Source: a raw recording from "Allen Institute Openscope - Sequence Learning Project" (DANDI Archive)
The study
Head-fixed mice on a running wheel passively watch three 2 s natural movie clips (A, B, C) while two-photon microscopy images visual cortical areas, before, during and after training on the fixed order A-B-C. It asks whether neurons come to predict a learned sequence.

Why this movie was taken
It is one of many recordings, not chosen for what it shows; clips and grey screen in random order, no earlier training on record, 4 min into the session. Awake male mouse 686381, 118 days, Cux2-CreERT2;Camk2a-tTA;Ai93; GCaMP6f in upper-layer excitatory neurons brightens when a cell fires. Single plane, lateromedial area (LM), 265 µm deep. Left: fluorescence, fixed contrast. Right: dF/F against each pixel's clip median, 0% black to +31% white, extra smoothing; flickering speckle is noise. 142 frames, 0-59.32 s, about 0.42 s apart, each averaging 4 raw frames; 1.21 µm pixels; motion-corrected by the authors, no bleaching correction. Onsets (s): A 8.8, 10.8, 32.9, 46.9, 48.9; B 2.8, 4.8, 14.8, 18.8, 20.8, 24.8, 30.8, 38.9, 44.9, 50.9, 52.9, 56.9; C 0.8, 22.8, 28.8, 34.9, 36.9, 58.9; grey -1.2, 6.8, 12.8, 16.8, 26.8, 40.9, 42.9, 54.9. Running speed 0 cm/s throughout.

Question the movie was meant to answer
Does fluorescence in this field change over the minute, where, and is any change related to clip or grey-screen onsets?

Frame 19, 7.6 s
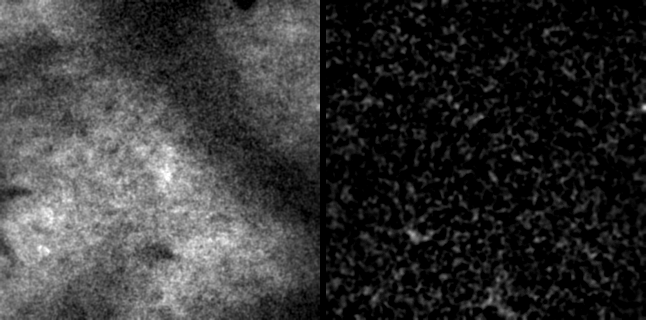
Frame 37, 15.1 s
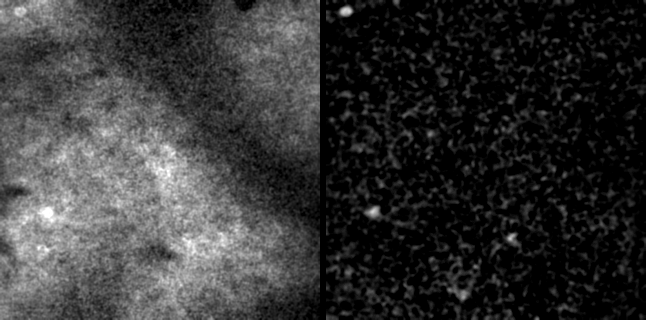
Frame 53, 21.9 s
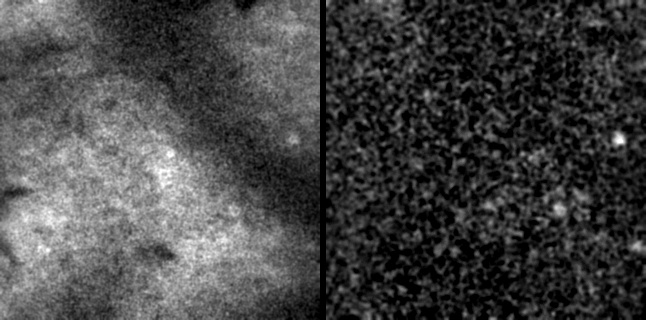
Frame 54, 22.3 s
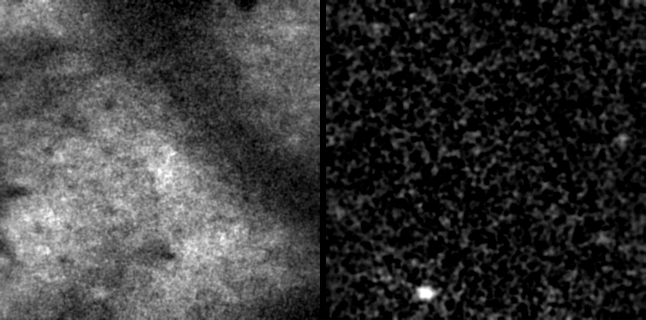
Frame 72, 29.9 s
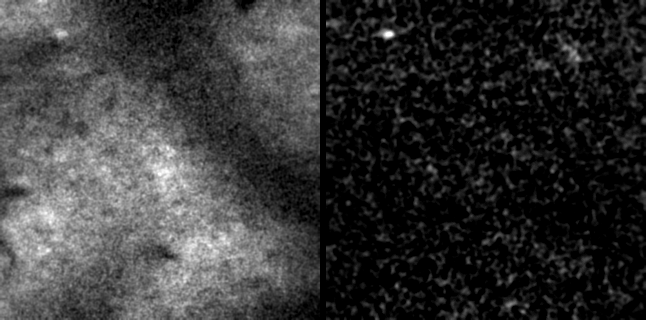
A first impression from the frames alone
One LM neuron fires early in all twelve showings of clip B, with stable timing and variable strength. Seen: the soma lights 0.1-0.8 s after every B onset (2.9, 15.1, 25.2, 45.4, 51.3 and 57.2 s are clear), whether grey, A, B or C came before. It is dark in the frame before each B and shows no comparable response to A, C or grey. Its strength ranges from barely detectable (39.1 s) to saturating (53.4 s). Inference: an early feature of B drives it, and gain varies independently of timing. Known: repeated natural movies evoke timed episodes with variable gain in mouse V1. The notes say this position showed no B response five days later, so representational drift, training or a registration error at the field corner could each explain the loss.

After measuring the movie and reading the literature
One neuron answered every start of clip B
A single neuron in a mouse's visual cortex lit up within about a second of every one of twelve showings of the same film clip, with very uneven strength, and five days later, during training in a fixed clip order, the same spot no longer answered that clip.

What could not be tested comes first: the clip images, gaze, pupil, receptive field and full-rate trace were not available, so the cause of the response, of its changing strength and of its later loss is open.

The neuron is real. A small soma in the upper-left corner of this lateromedial field brightened after 12 of 12 starts of clip B and after none of the 17 complete showings of A, C or grey. The weakest B peak, 8.4%, exceeds the largest other peak, 5.8%, and the separation holds in each half of the minute. It was the most selective of 94 sites. Leftover motion is under half a pixel and hardly follows the trace.

The reader's account needs two corrections. Timing is steady only to about one movie frame of 0.42 s: a fit with one fixed latency is clearly worse than one with jitter of up to about 0.4 s. And the cell gives a faint answer to A with the same footprint. Strength varied about fourfold, without following time, brightness or movement. B came after grey, C, B and once A, and always worked, so the simplest reading is that something early in B drives the cell. That is inference. Frame averaging and the contrast ceiling blur timing and can trim the biggest event, but cannot produce a B-only signal.

Clip-locked cells appear in all five other movies. Timed episodes with variable gain are already published for repeated movies in mouse V1. What is new is one example in LM.

Five days later, during fixed-order training, the same plane registers well and the cell lies further inside the image. The B response is absent and a faint A response remains. Of 22 sites selective on day 1, 9 kept clip and moment, 8 lost selectivity and 5 changed. Loss is thus common here, as in published V1 work, and ordinary drift is the default.

One lead was followed and mostly failed. All five changes went to an earlier point in the sequence, as prediction would require; the clearest site answered 9 of 9 A showings after being a patchy B cell. But over 104 sites, weighted equally, there is no bias to the preceding clip (p=0.89); the size-weighted result (p=0.13 or 0.012 by method) leans on that one site, and two of the five are poorly matched in position. One mouse, no untrained control and no random-order block after training: the full recordings could settle it. No source paper was found.

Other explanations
1. Motion or neuropil artefact: about 1%; shifts at most 0.35 px per axis, ring subtracted, soma-shaped.
2. Chance from choosing the best of 94 sites: under 1%; complete separation in both halves. Label shuffles do make false selective sites (mean 6.4 of 104 v 21 seen on day 1), so weak sites, unlike this one, are doubtful.
3. Response to any onset: about 2%; A, C and grey onsets give at most 5.8%.
4. Arousal, pupil or eye position as part of the gain: about 50%, untestable here.
Day-5 loss: drift about 45%; gaze, receptive-field position or small depth change about 25% (nine sites stable, against a wholesale change); order context (B always follows A on day 5) about 15%, the single day-1 A-to-B trial gave 20.7%; sequence learning about 10%; registration under 5%.

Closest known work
Nearest: PMC8397750 (Xia et al. 2021; opened, passages): mouse V1 responses to repeated natural movies are sparse, precisely timed episodes with variable gain; same phenomenon. Differs: V1, weeks, one movie. Left as new: only one LM example.
PMC8397766 (Marks & Goard 2021; opened, passages): V1 movie response peaks appear and disappear between sessions, sometimes suddenly; trial gain correlates with pupil size (r=0.31, movies). Same as the day-5 loss; it leaves higher visual areas for future work. It cites an earlier study of drift in firing rate (Deitch et al.), not found, not opened.
PMC9481246 (opened, passages): behavioural state contributes to apparent drift in Allen movie data; a rival for gain.
PMC10849505 (opened, passages): V1 before and after 5-day grating-sequence training; cells not tracked; no move of preference to the preceding element in the passages read.
PMC10619982 (abstract only): movie fields through thalamus, cortex and hippocampus.

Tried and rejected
Motion and field brightness as cause: rejected. Stable timing finer than a frame: rejected. Repetition enhancement: p=0.018 here, but 6/14, 1/2 and 4/7 tests elsewhere went that way (overlapping cells), so not general. Registration error for the loss: rejected. Labels swapped between days: rejected, nine sites keep clip and epoch. General backward shift with training: not supported (p=0.89 equal weight). Firing before A onset on day 5 at (196,67): frames from 0.09 s before A are bright, but four-frame averaging and an unknown time-stamp convention prevent the claim. Target's day-5 A response: p=0.002 by label shuffle but 3.8% of 552 grid positions reached as high, so weak.
Could processing make the main result? Four-frame averaging blurs timing by 0.42 s and hides latency; dF/F display clipping can lower the largest value; neither can create B-only events. The one-minute excerpt limits how far selectivity can be generalised, and picking this cell from 94 sites inflates its apparent reliability. Only single planes are shown, no projection in depth.

